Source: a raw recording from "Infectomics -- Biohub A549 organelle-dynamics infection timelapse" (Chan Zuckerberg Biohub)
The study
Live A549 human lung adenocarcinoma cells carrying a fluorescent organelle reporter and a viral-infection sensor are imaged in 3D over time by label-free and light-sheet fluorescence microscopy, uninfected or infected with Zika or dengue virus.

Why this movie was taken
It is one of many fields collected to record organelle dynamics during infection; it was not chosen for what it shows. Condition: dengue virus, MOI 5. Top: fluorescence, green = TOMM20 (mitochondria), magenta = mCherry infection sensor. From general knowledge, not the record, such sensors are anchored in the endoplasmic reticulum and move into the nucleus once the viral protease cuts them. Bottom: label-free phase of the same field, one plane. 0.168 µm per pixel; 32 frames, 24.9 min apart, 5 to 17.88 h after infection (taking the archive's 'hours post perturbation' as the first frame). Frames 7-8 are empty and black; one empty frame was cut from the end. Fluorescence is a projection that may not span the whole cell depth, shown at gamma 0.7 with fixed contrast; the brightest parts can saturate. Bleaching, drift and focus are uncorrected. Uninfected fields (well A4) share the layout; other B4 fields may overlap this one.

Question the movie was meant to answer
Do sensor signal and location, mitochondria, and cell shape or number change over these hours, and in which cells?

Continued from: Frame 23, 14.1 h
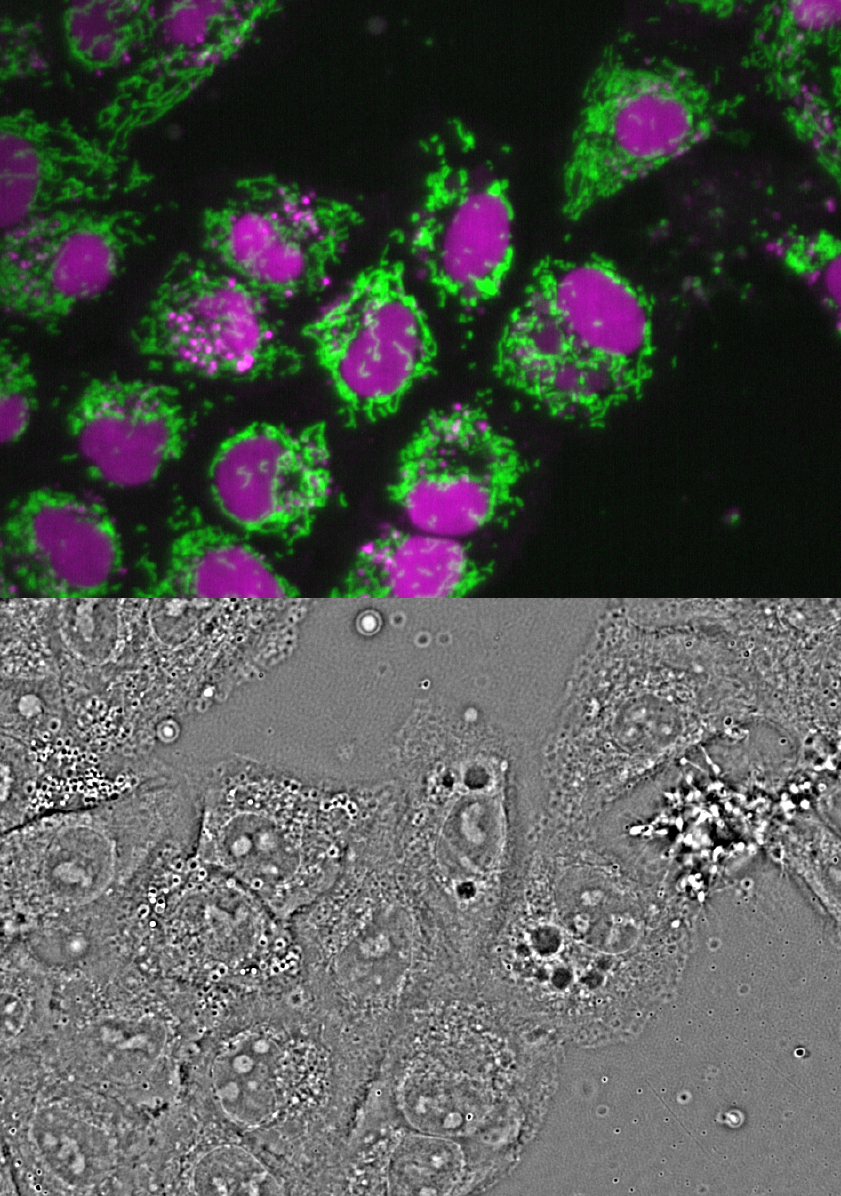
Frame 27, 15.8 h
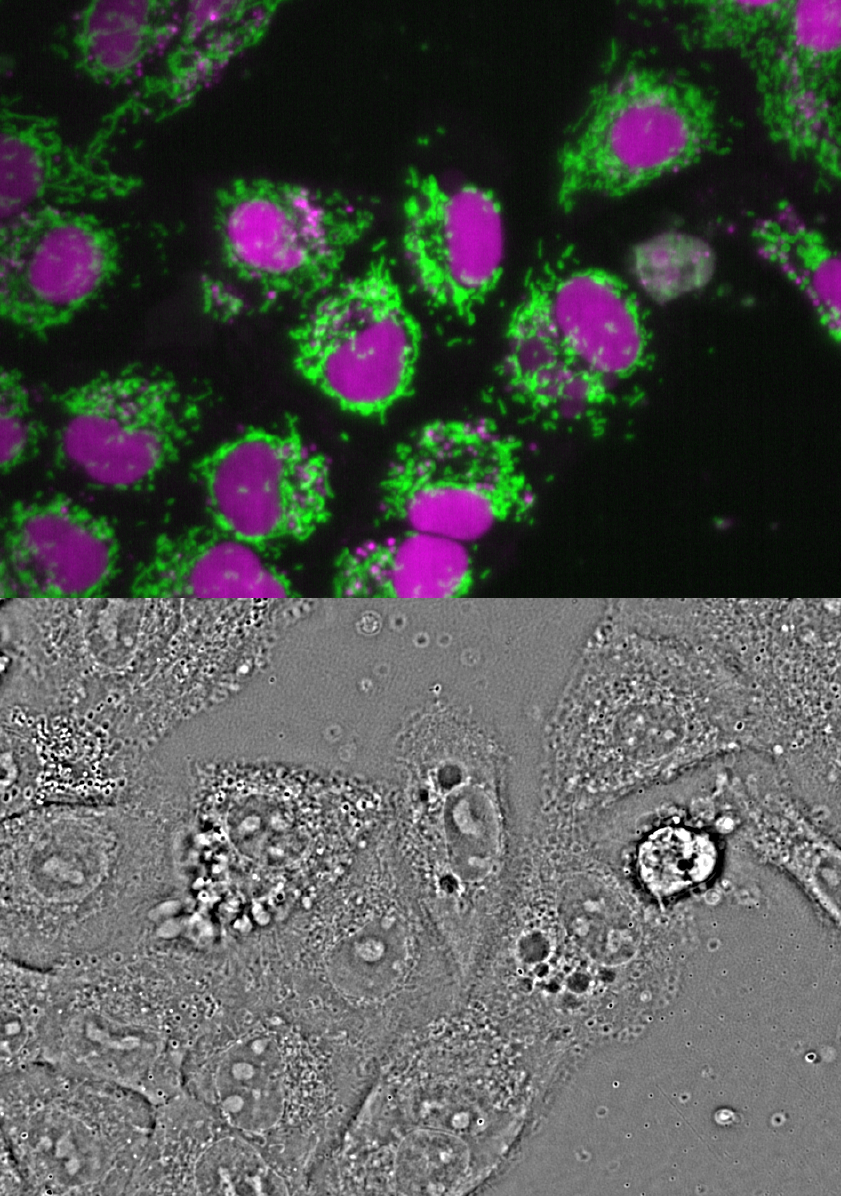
A second cell is probably dying by apoptosis, and its collapse is as abrupt as the first. The lower puncta-rich cell was still spread at 15.4 h, with its nucleus and mitochondria in place; by 15.8 h it is a blebbed mass pressed against its upper neighbour. Only a scrap of TOMM20 and mCherry remains in view, although the lifted body may lie outside the projection. Its nucleus had held reporter from the start, so it was probably infected, but mCherry did not surge beforehand and a viral cause is possible, not shown.

The first dead cell's scattered bodies have drawn together into one compact corpse, now carrying diffuse TOMM20-channel and mCherry signal. Organelle boundaries have probably failed, though autofluorescence could contribute.

The central daughters no longer show the long mitochondrial threads that crossed their nuclei, but curved and joined threads persist in the cytoplasm beside the nuclei. The rebuilt networks therefore remain; threads over the nucleus come and go with movement or focus. The thread-rich cell across the gap keeps its raised nuclear mCherry.

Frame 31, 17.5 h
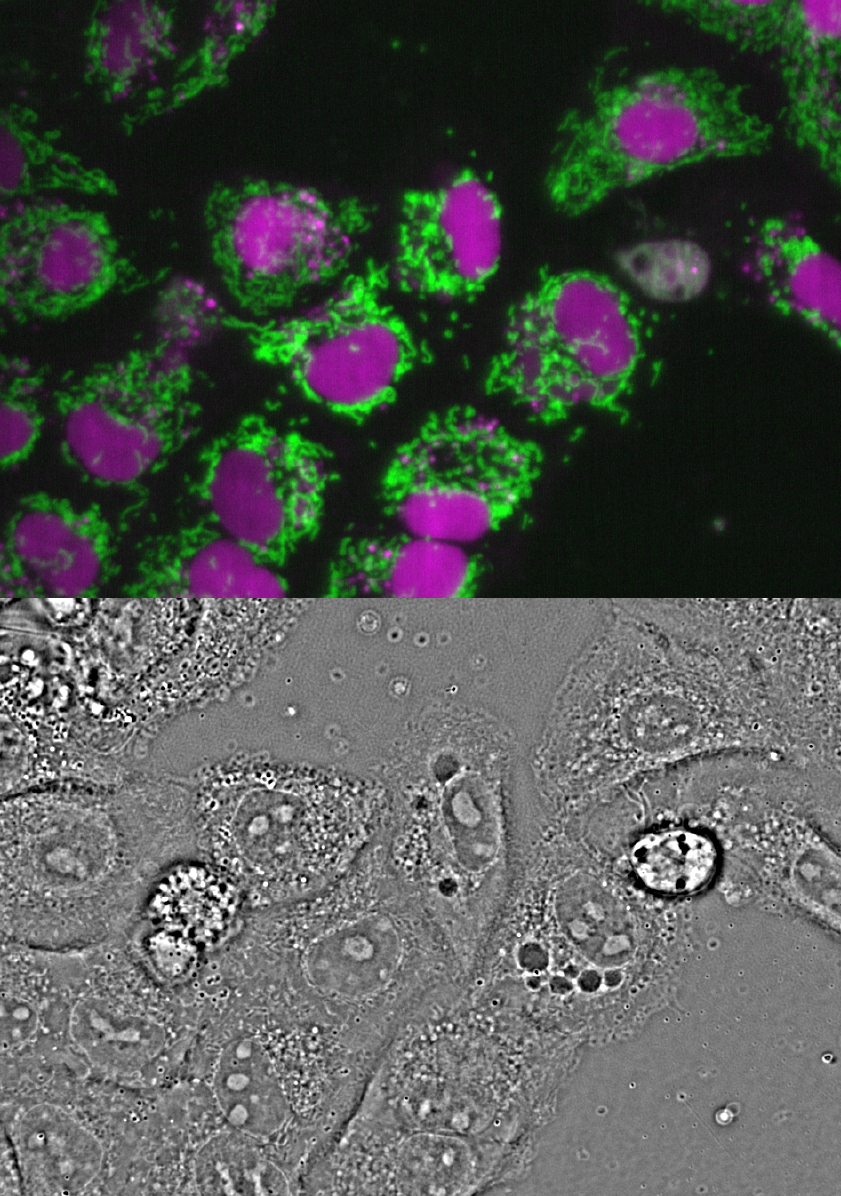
The second dying cell has gone through apoptotic contraction, confirming the 15.8 h suspicion. Its loose blebs drew into a ball by 16.2 h and a smaller, granular body by 17.0 h, with one lobe left apart. Its nuclear mCherry and TOMM20 network are gone, but mCherry puncta persist in the remains, which suits a reporter trapped in degradation-resistant compartments such as lysosomes. The older corpse stays diffuse, with unstained holes, as expected once organelle organization has failed.

The central cell beside the new corpse carries a bundle of mitochondria toward it by 17.5 h, probably along microtubules in a spreading cytoplasm. The epithelium may be closing the vacated space, with little bare substrate showing there.

A thread crosses this cell's nucleus at 17.0 h and is mostly gone 25 minutes later, which again fits movement or focus, not fission. In the larger vacuolated daughter, joined threads persist. A blebbed mass has also appeared at the field edge, over cells whose nuclei and mitochondria still look organized, so it may be another dying cell or a body lying on living ones.

The thread-rich cell's nuclear mCherry stays roughly 40-60% above its 10.4 h level, so this rise has lasted hours and probably reports continued reporter release or production; the surviving puncta-rich nucleus does not share it.

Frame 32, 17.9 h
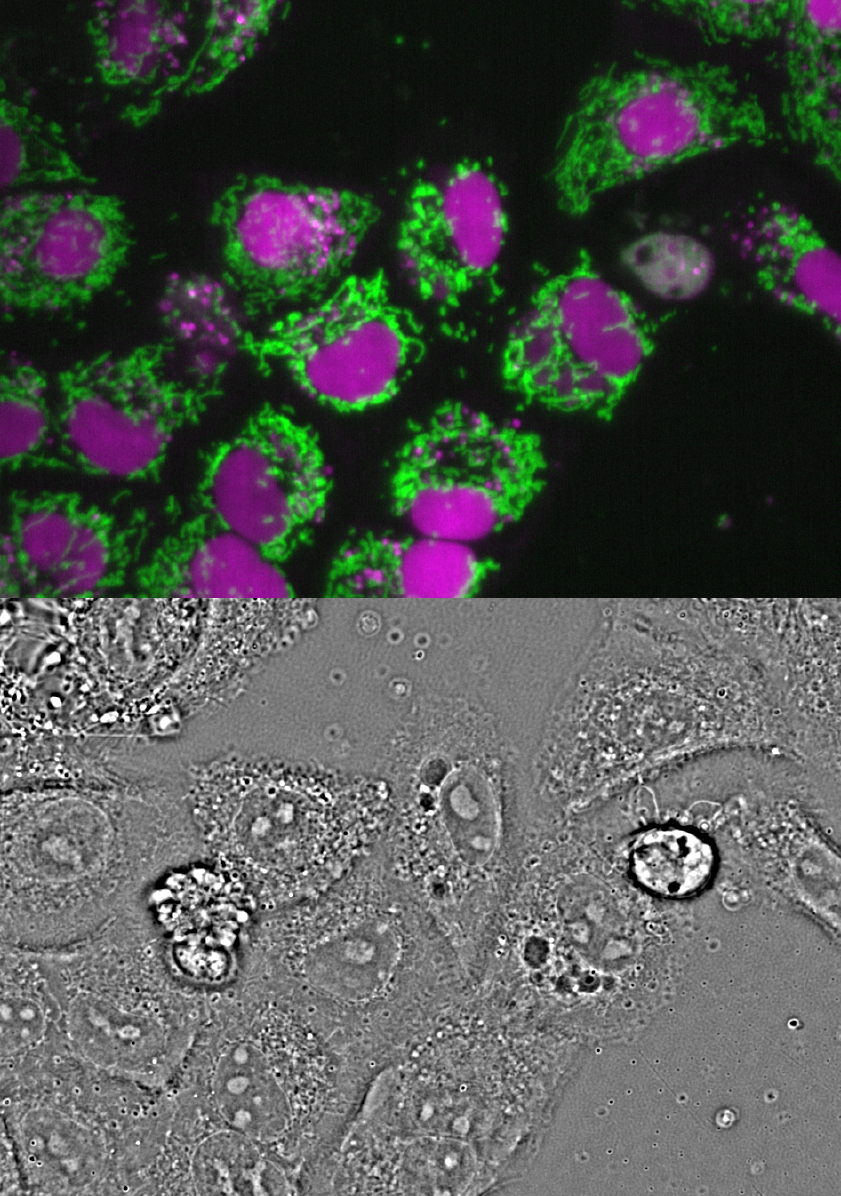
The second corpse is still disintegrating: its fine granules have become larger, loosely packed blebs by 17.9 h, with the separate lobe still attached and the mCherry puncta retained. Late apoptotic swelling would fit, though a shifted focal plane could coarsen its appearance. The older corpse is unchanged, and no neighbour visibly engulfs either body. In the cell bordering the older corpse on its far side, many mitochondria are small rings, a form other cells take under stress, though its cause here is unknown.

The central cell's mitochondrial bundle has broadened rather than advanced, so my suggestion that it was closing the vacated space gains no support. Joined threads persist across the nucleus of the larger vacuolated daughter, while its sister, of the same age, keeps mostly short rods; cell-cycle timing alone therefore does not explain mitochondrial form. The blebbed mass at the edge remains unresolved.

The thread-rich cell ends with about half again as much nuclear mCherry as at 5 h. Living nuclei still hold the reporter and their cytoplasm very little, the reverse of uninfected cells at the same hour, so most are probably infected. Division and death caused the largest later redistributions. Neither the deaths nor the mitochondrial differences can yet be assigned to dengue.

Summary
These A549 cells keep mCherry in the nucleus by import and hold mitochondria in networks balanced between fusion and fission. At 5 h nearly every nucleus already contained mCherry, several times the cytoplasmic level in most cells, whereas uninfected cells keep it in a reticular cytoplasm around darker nuclei. Most cells had therefore probably cut the sensor before imaging began. Cytoplasmic reporter kept falling, by roughly 40% from 5.0 to 6.7 h, while one edge nucleus nearly doubled.

Division caused the clearest reversible changes. The vacuolated cell lost its nuclear barrier by 8.3 h and was two cells by 8.7 h; the central cell rounded at 8.7 h and split by 9.2 h; a large dim cell divided between 11.6 and 12.5 h. In each, reporter mixed with the cytoplasm and soon returned to daughter nuclei. Mitochondria were short in the mitotic cells whose mitochondria were described, and recovered threads slowly and unevenly over hours.

Two cells died with apoptosis-like contraction and blebbing. One, across the gap, collapsed at 12.5 h and became a compact corpse with diffuse signal by 15.8 h. A puncta-rich cell collapsed at 15.8 h and was still breaking up at 17.9 h. Neither showed a nuclear mCherry surge beforehand.

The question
The movie answers partly. Cell number and shape changed clearly: three divisions (8.3–9.2 and 11.6–12.5 h) and two deaths (12.5 and 15.8 h onward), with an unresolved blebbed mass at the edge. Sensor location had mostly changed before 5 h; afterward the cytoplasm lost its remaining reporter, the edge cell reached about 2.6 times its starting nuclear level by 8.3 h, and the undivided thread-rich cell gained about half by 17.9 h, mainly after 12 h. Puncta-rich nuclei fluctuated with the whole field, following focus. Mitochondria shortened around division, then partly lengthened, in the central daughters from about 10.8 h and in the larger vacuolated daughter later; focus limits finer claims.

Most cells are probably infected, judged by comparison with the uninfected well. That is not proof: this well was not imaged before virus, and 5 h is earlier than the roughly 8 h onset reported for a similar sensor in another cell line [PMC9640912]. Whether dengue caused the deaths or mitochondrial changes is not answered. No clear death was seen in sampled frames of three uninfected fields and at least three occurred in another field of this well, but these are few cells. Viral protein staining, images before infection and counts over many fields would decide it.

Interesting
1. Sister cells rebuild mitochondria differently. At 17.9 h one vacuolated daughter has joined threads while its sister keeps mostly short rods. Unequal inheritance or different fission activity could explain this; confidence is moderate, because depth differs. Test with full 3D tracking of many sister pairs and Drp1 or mitofusin perturbation.

2. The vacuoles survive division, pass unevenly to daughters, and several coincide with mCherry. Vacuolated cells also occur in the uninfected well, so infection is not required. They could be swollen endolysosomes or ER-derived compartments holding reporter. Persistence is certain, contents are not. Test with LAMP1, dextran and ER markers in 3D, in infected and uninfected cells.

3. mCherry puncta outlast nuclear mCherry and the mitochondrial network in the second corpse (17.9 h), whereas the first became mostly diffuse. Lysosomes may stay intact until late in death, or the cells may have died differently. Uninfected cells carry such puncta too, so they do not mark infection. Confidence is low with two deaths. Test with lysosomal, caspase and membrane-permeability reporters.

